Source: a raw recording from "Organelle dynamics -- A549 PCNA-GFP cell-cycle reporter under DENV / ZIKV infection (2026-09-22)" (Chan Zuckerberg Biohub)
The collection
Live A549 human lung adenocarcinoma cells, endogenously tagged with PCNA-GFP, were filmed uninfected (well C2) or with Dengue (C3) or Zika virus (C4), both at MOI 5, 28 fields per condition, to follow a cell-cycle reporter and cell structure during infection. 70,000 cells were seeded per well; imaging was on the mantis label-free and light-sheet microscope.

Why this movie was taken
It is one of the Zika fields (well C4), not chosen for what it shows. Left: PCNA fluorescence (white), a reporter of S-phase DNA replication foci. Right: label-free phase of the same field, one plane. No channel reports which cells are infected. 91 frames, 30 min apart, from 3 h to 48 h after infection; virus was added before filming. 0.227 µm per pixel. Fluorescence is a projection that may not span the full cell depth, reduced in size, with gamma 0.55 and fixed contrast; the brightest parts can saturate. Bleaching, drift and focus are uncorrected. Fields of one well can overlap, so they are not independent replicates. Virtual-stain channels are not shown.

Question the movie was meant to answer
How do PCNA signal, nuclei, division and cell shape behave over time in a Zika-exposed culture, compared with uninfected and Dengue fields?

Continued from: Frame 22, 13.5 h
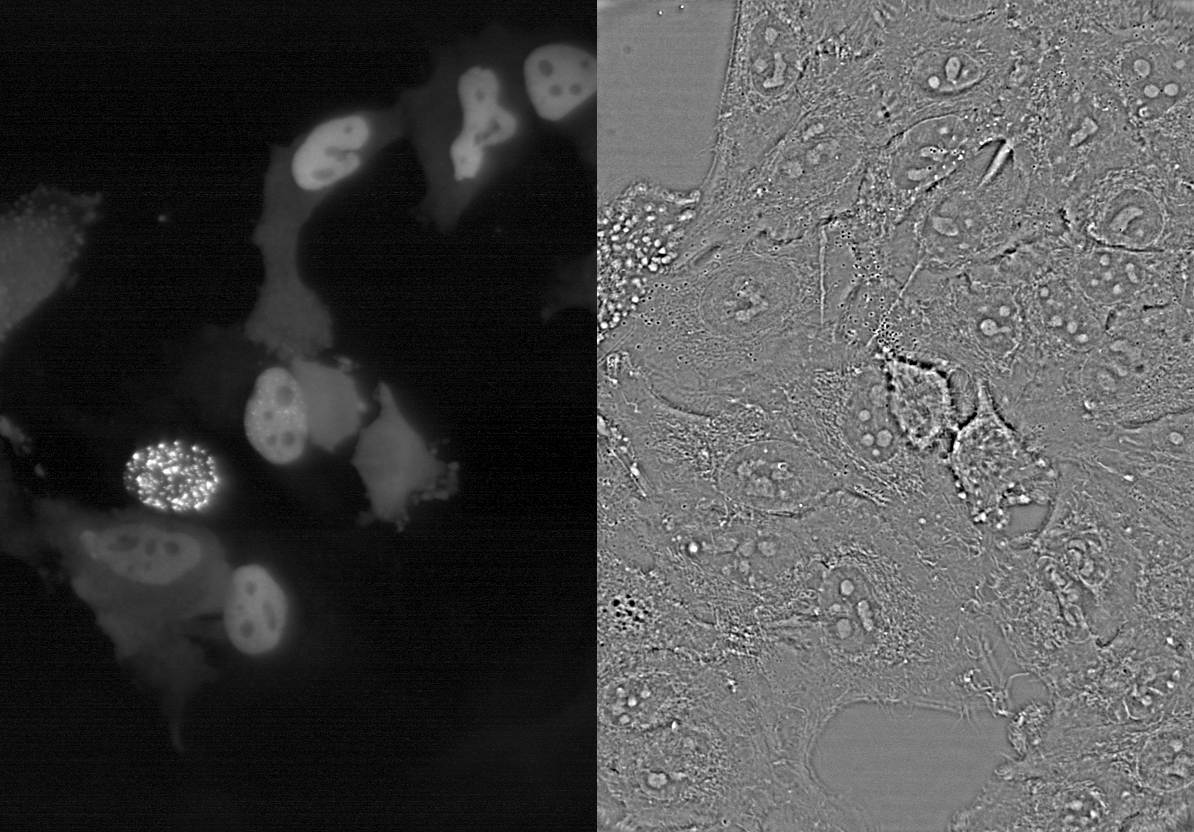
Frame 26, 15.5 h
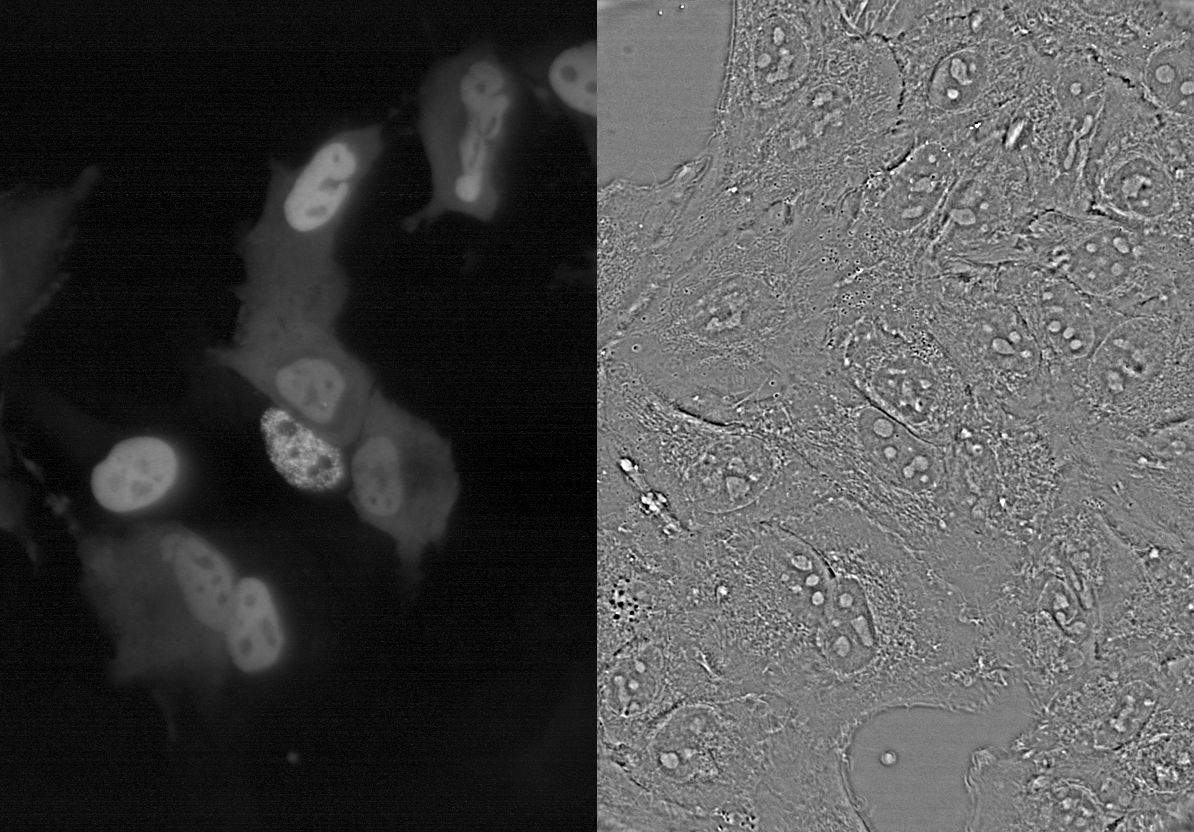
The system passes three cell-cycle steps almost together. The last of the two original replicating nuclei finishes S phase: its large PCNA foci drop to a few points by 14.0 h and are gone by 14.5 h. The clamps are probably unloaded as late domains complete, leaving the nucleus in G2. Its neighbour, which had only scattered points at 13.5 h, carries dense fine foci throughout by 14.0 h and keeps them, confirming entry into S phase. The burst within 30 min fits near-synchronous firing of early origins.

The two daughters of the 13.5 h division enter G1. Faint nuclei appear at 14.0 h and sharpen, with dark nucleoli, by 15.0 to 15.5 h as the cells flatten. Much PCNA stays cytoplasmic, so re-import lags behind spreading.

The knobbly cell at the layer's edge was smooth by 14.0 h, so its bumps were probably surface blebs that retracted, not vesicles, arguing against terminal stress. One lobed nucleus stretches into a thin, beaded strand, probably squeezed by its cell's movement. Nothing here identifies Zika.

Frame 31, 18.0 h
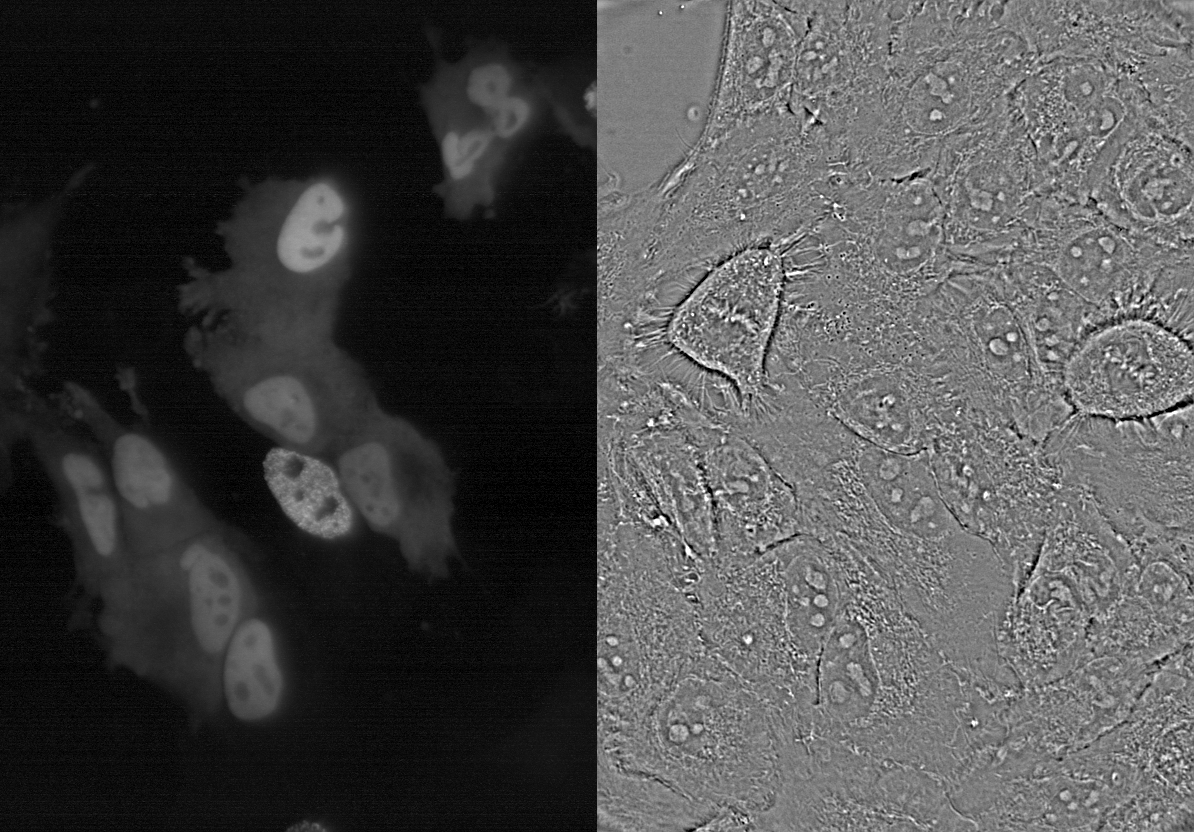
The second original replicating cell now divides, confirming that it was in G2. At 16.0 h its nucleoli fade while its cytoplasm contracts. By 16.5 h it is a sphere with PCNA spread through it, so the nuclear envelope has opened. At 17.0 h there are two blebbing daughters, probably from contractile cortex at mitotic exit. PCNA is regathering in their nuclei, and by 18.0 h they are flat, with nucleoli returning, as expected of early G1. Both cells seen replicating at 3 h have therefore completed S phase and mitosis.

The neighbouring nucleus keeps fine foci, still early-to-mid S, while a nucleus at the upper edge gains foci by 17.0 h, probably entering S. The beaded nucleus draws back into compact lobes.

At 18.0 h two unlabelled cells contract onto retraction fibres, probably entering mitosis; however, another contracted at 17.0 h and flattened without clear division. Lamellae have covered the lower gap.

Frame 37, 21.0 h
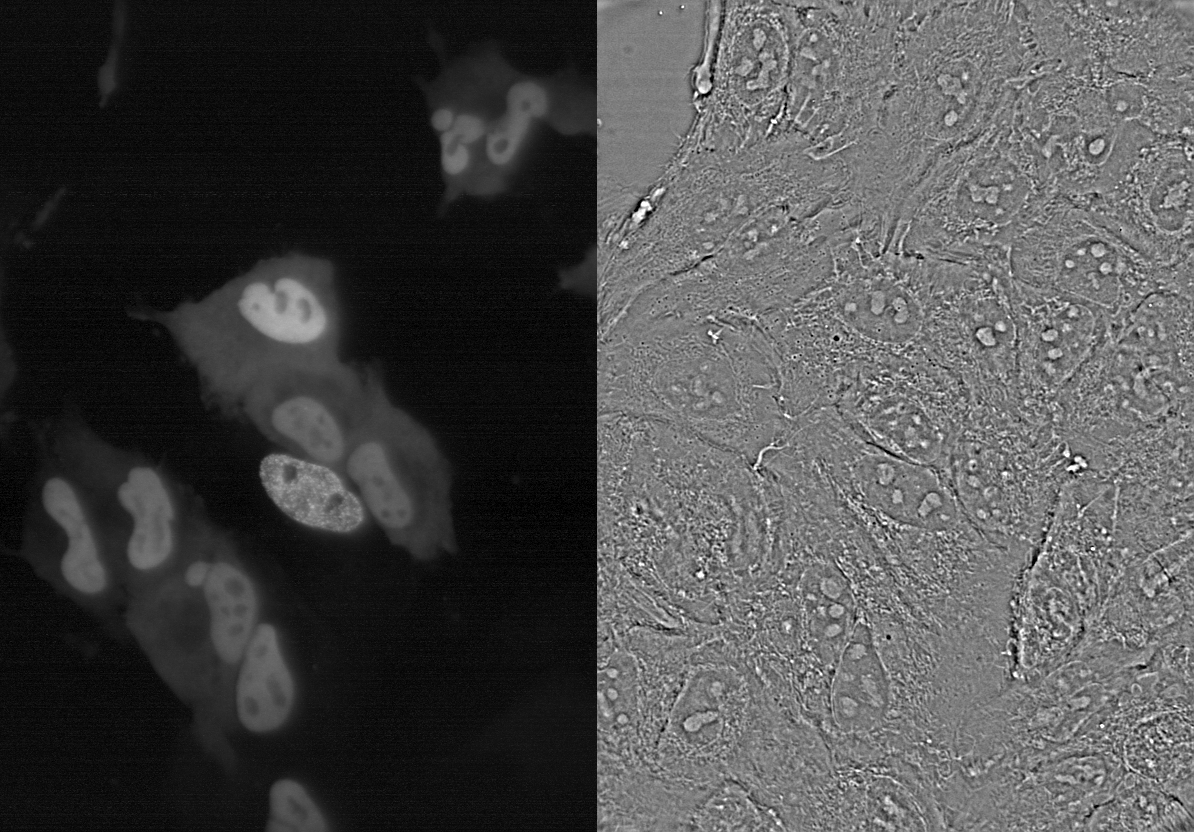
Two unlabelled cells complete division early in this interval, so mitosis continues about 19 h after infection began. In the contracted cell at the layer's left, chromosomes already lie in a band at 18.0 h, as at metaphase. By 18.5 h it is flat and holds two nuclei with small nucleoli, and at 19.0 h a bright body, probably the midbody, lies between them. The other still has clumped chromosomes at 18.0 h and a central band at 18.5 h; by 19.0 h it has flattened, with a new border across it, so division is likely there too. Both stayed on retraction fibres without becoming spherical, so a contracted outline alone does not rule mitosis out.

The remaining replicating nucleus keeps dense fine PCNA foci, now seven hours after they filled it. A nucleus at the lower border, speckled at 18.0 h, comes further into view smooth by about 20.0 h, possibly having finished S phase, though only part of it was visible.

The two daughters of the 17.0 h division, now the leftmost nuclei, bend and become constricted without losing their smooth PCNA, as in soft G1 nuclei deformed by cytoskeletal forces. The small body on the nucleus below rounds up into a knob, still either a bleb or micronucleus. The cell with the strongest PCNA withdraws its frilled lamella into a tapered point, and its nucleus turns after 20.5 h, suggesting repolarisation.

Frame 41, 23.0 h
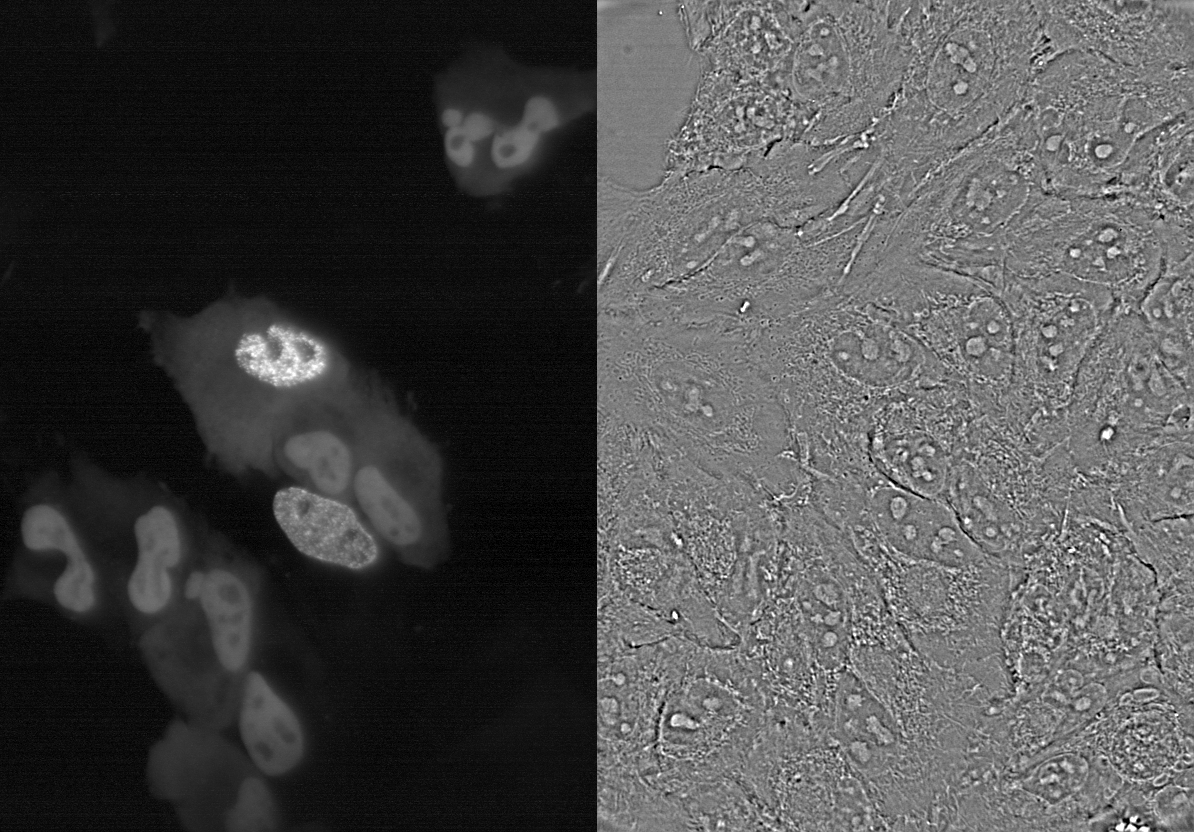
The cell with the strongest PCNA enters S phase, so its smooth nucleus was in G1. PCNA is even at 21.5 h, faintly mottled at 22.0 h, and dense with strong foci by 22.5 h, persisting at 23.0 h. Clamps are probably loading at many early origins at once; the background between foci darkens, as expected if they draw on the free nuclear pool. Zika exposure has therefore not prevented S-phase entry here about 22 h after infection began. The earlier replicating nucleus remains in S phase, nine hours in, without the large late-S clusters.

An unlabelled cell at the layer's edge divides. Its single nucleus still has nucleoli at 21.5 h; at 22.0 h the cell has drawn in around a central chromosome band, and by 22.5 to 23.0 h it is flat, with two nuclei regaining nucleoli.

At the lower border, the labelled nucleus disappears by 21.5 h as PCNA becomes diffuse; at 22.0 h phase shows a rounded, blebbing cell there. It re-spreads, and a faint nucleus is visible by 23.0 h. Mitosis after the suspected end of S phase fits, but the border hides any sister, and movement out of view remains possible. An unlabelled cell blebs further along the same border at 22.5 h; mitotic exit and death both remain open.

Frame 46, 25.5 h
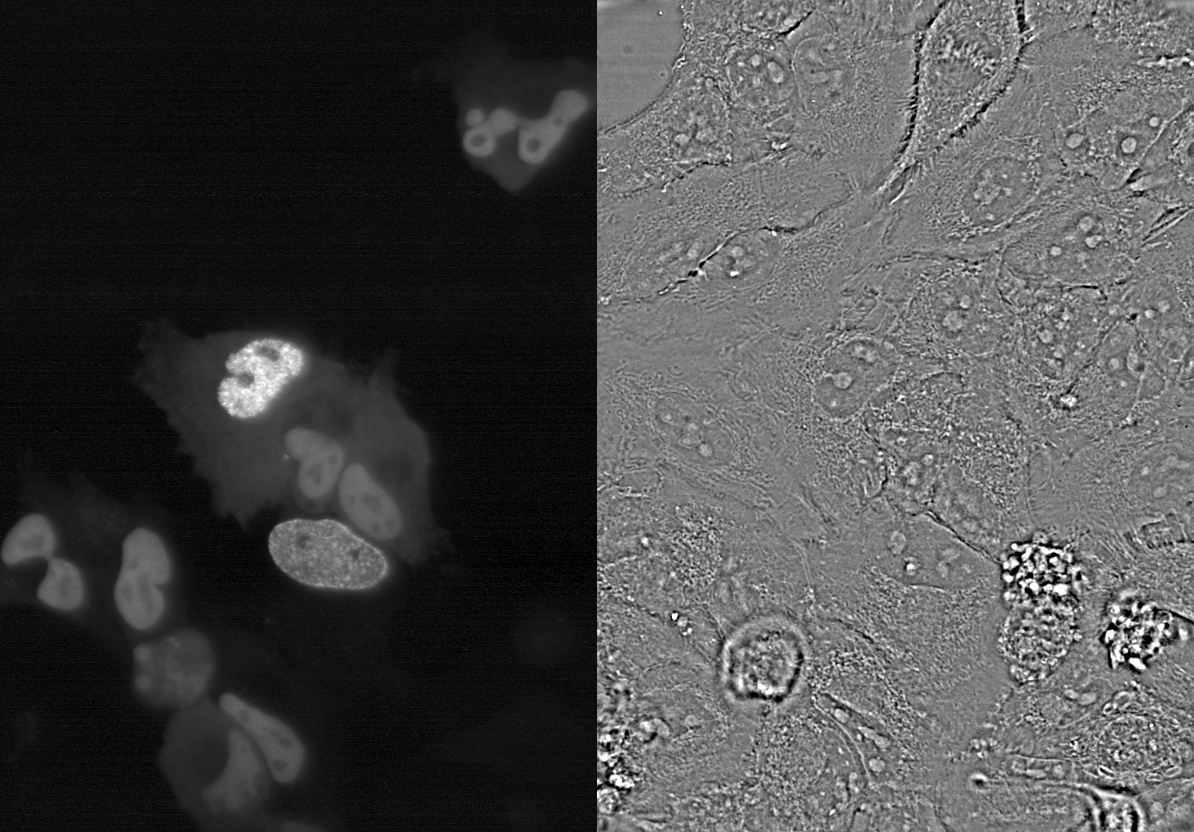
Cell death now appears in the culture. The PCNA-tagged cell whose nucleus carried the small bump collapses by 23.5 h. Its surface erupts in blebs and its smooth nucleus breaks into uneven PCNA patches. By 24.5 h it is a rounded, thick-edged body with dim PCNA and scattered spots. It forms no daughters and does not re-spread for two hours, so apoptosis, with later swelling and membrane failure, fits better than mitosis. Whether the bump was an early sign is a guess.

Unlabelled cells follow: blebbing at the layer's left by 24.0 h, then two neighbours across the layer, by 24.5 and 25.5 h. In other A549 work, Zika caused shrinkage, blebbing and caspase activity in cells lacking the RNA sensor RIG-I, while wild-type cells at a much lower virus dose survived for days (PMC7349056), so early death is possible here but not assured. Infection status is unknown and light stress cannot be excluded from this field alone.

Survivors still cycle. The older S-phase nucleus gains a PCNA rim and modest clusters, probably nearing mid S; the strongest keeps its foci. At the upper edge, an unlabelled cell has contracted by 25.5 h around a central band of chromosomes, so it is probably in metaphase. The leftmost nucleus narrows to a thin bridge between lobes.

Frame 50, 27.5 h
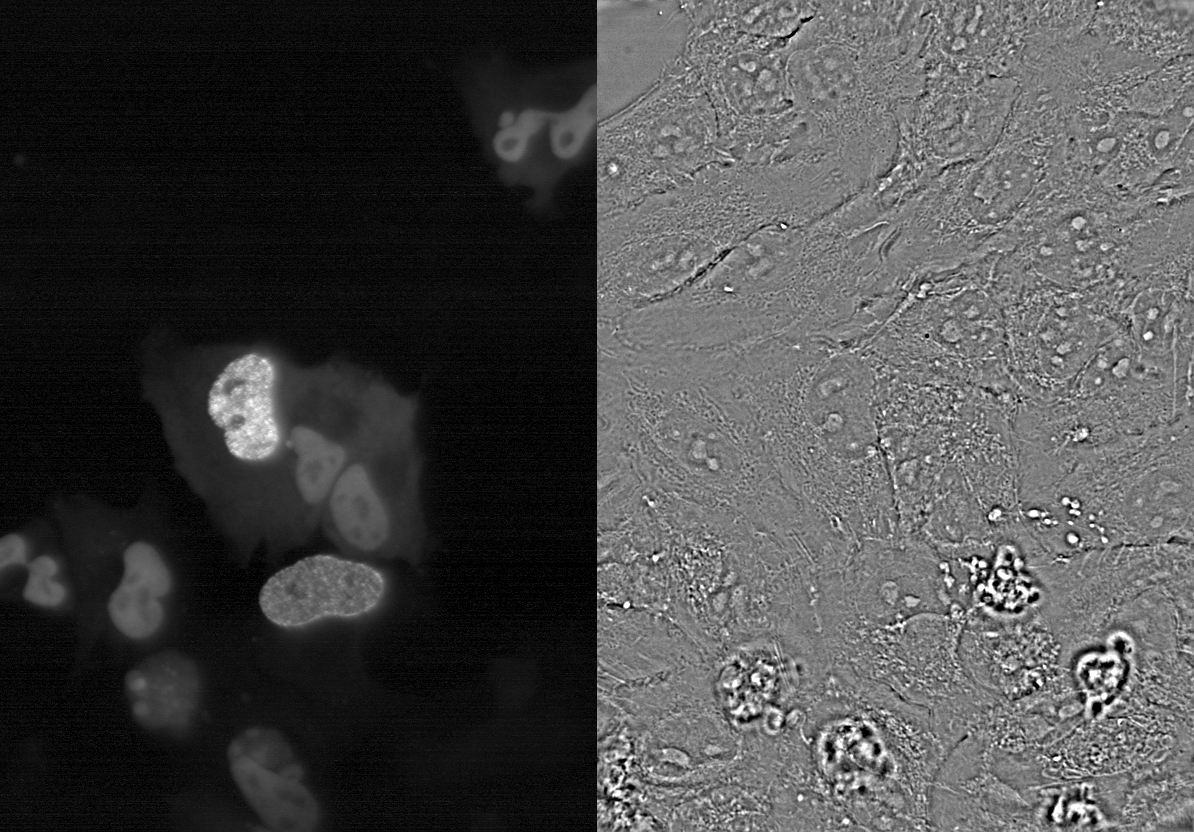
Death spreads to a second PCNA-tagged cell, the lower member of the bottom labelled pair. At 25.5 h its smooth nucleus still sits in a broad cytoplasm. By 26.0 h the cell has contracted into a mass of blebs, and by 27.0 h its PCNA is in patches, with no daughters forming. This fits apoptosis, in which caspases drive contraction and nuclear breakdown. Its neighbour's nucleus stays smooth, although the corpse overlaps it by 27.5 h.

The first dead labelled cell loses its swollen outline and breaks up from 26.5 h. Across the layer, one unlabelled corpse compacts and another sheds fragments, while a rounded cell at the lower border is blebbing by 27.5 h. The deaths cluster locally, but without an infection marker, Zika remains only one possible cause.

The upper-edge cell with the chromosome band flattens by 26.0 h. Its daughters are hard to see near the border, but a half-hour contraction around a band fits a completed division better than a plain contraction. Both S-phase nuclei keep their foci. The older, about 13.5 h in, has its rim but no large late-S clusters; that is not yet slow, since two uninfected cells in this collection reached large clusters 14 to 15 h after their foci appeared.

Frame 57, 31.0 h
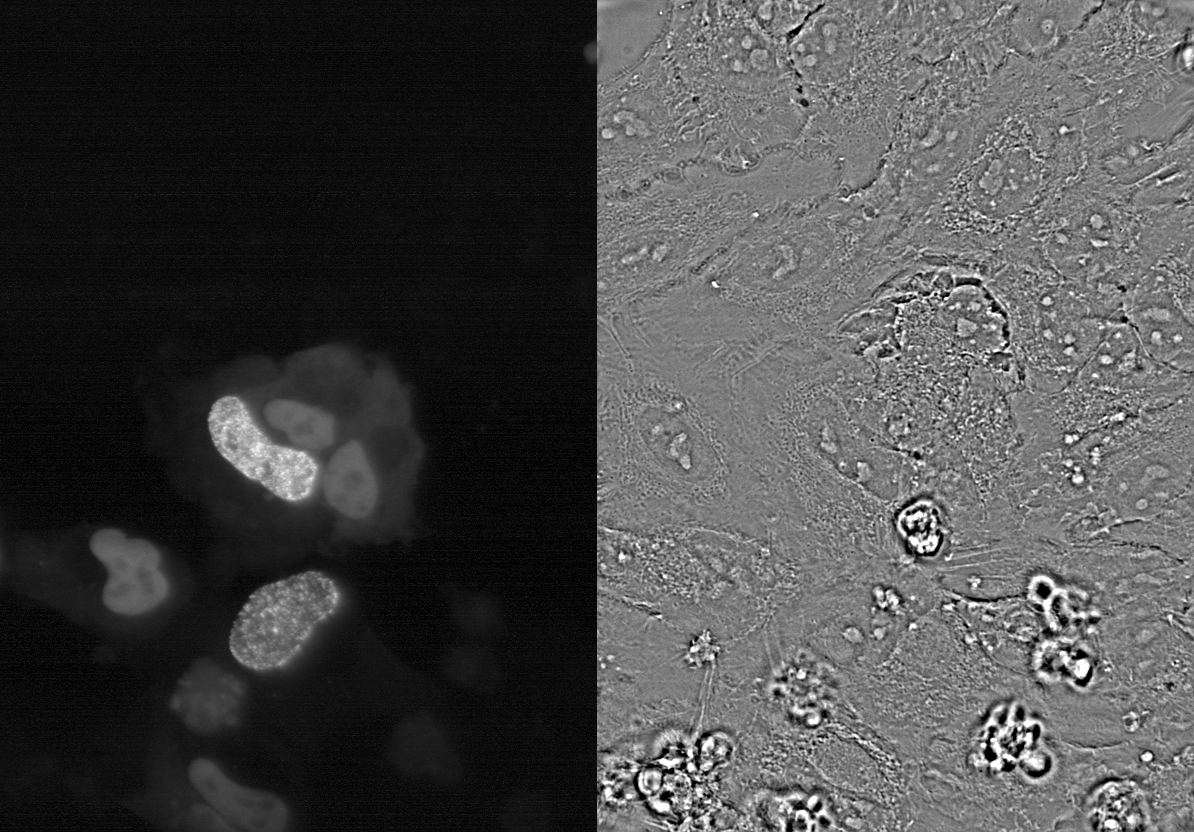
Death spreads through the lower layer while replication continues beside it. A cell lying between two corpses breaks into blebs by 28.0 h, the one below it by 29.5 h, and a group at the layer's lower left by 30.5 h. None forms daughters, so apoptosis again fits best. Some of these formerly unlabelled corpses now give a faint signal, perhaps autofluorescence or condensed low-level PCNA. The local clustering could reflect viral spread or shared stress; neither is shown.

The older S-phase nucleus advances in its programme: between 30.0 and 31.0 h its fine PCNA resolves into larger, discrete foci, as in mid-to-late S. At 16 to 17 h after onset this is only slightly later than the 14 to 15 h of two uninfected cells, so its early replication was near normal. The strongest nucleus keeps its foci while bending around a neighbour, and its labelled group develops a thick, ruffled border, probably from contraction.

The corner cluster withdraws within the last 30 min, leaving a thick-edged body at the border: rounding, death or departure are all possible.

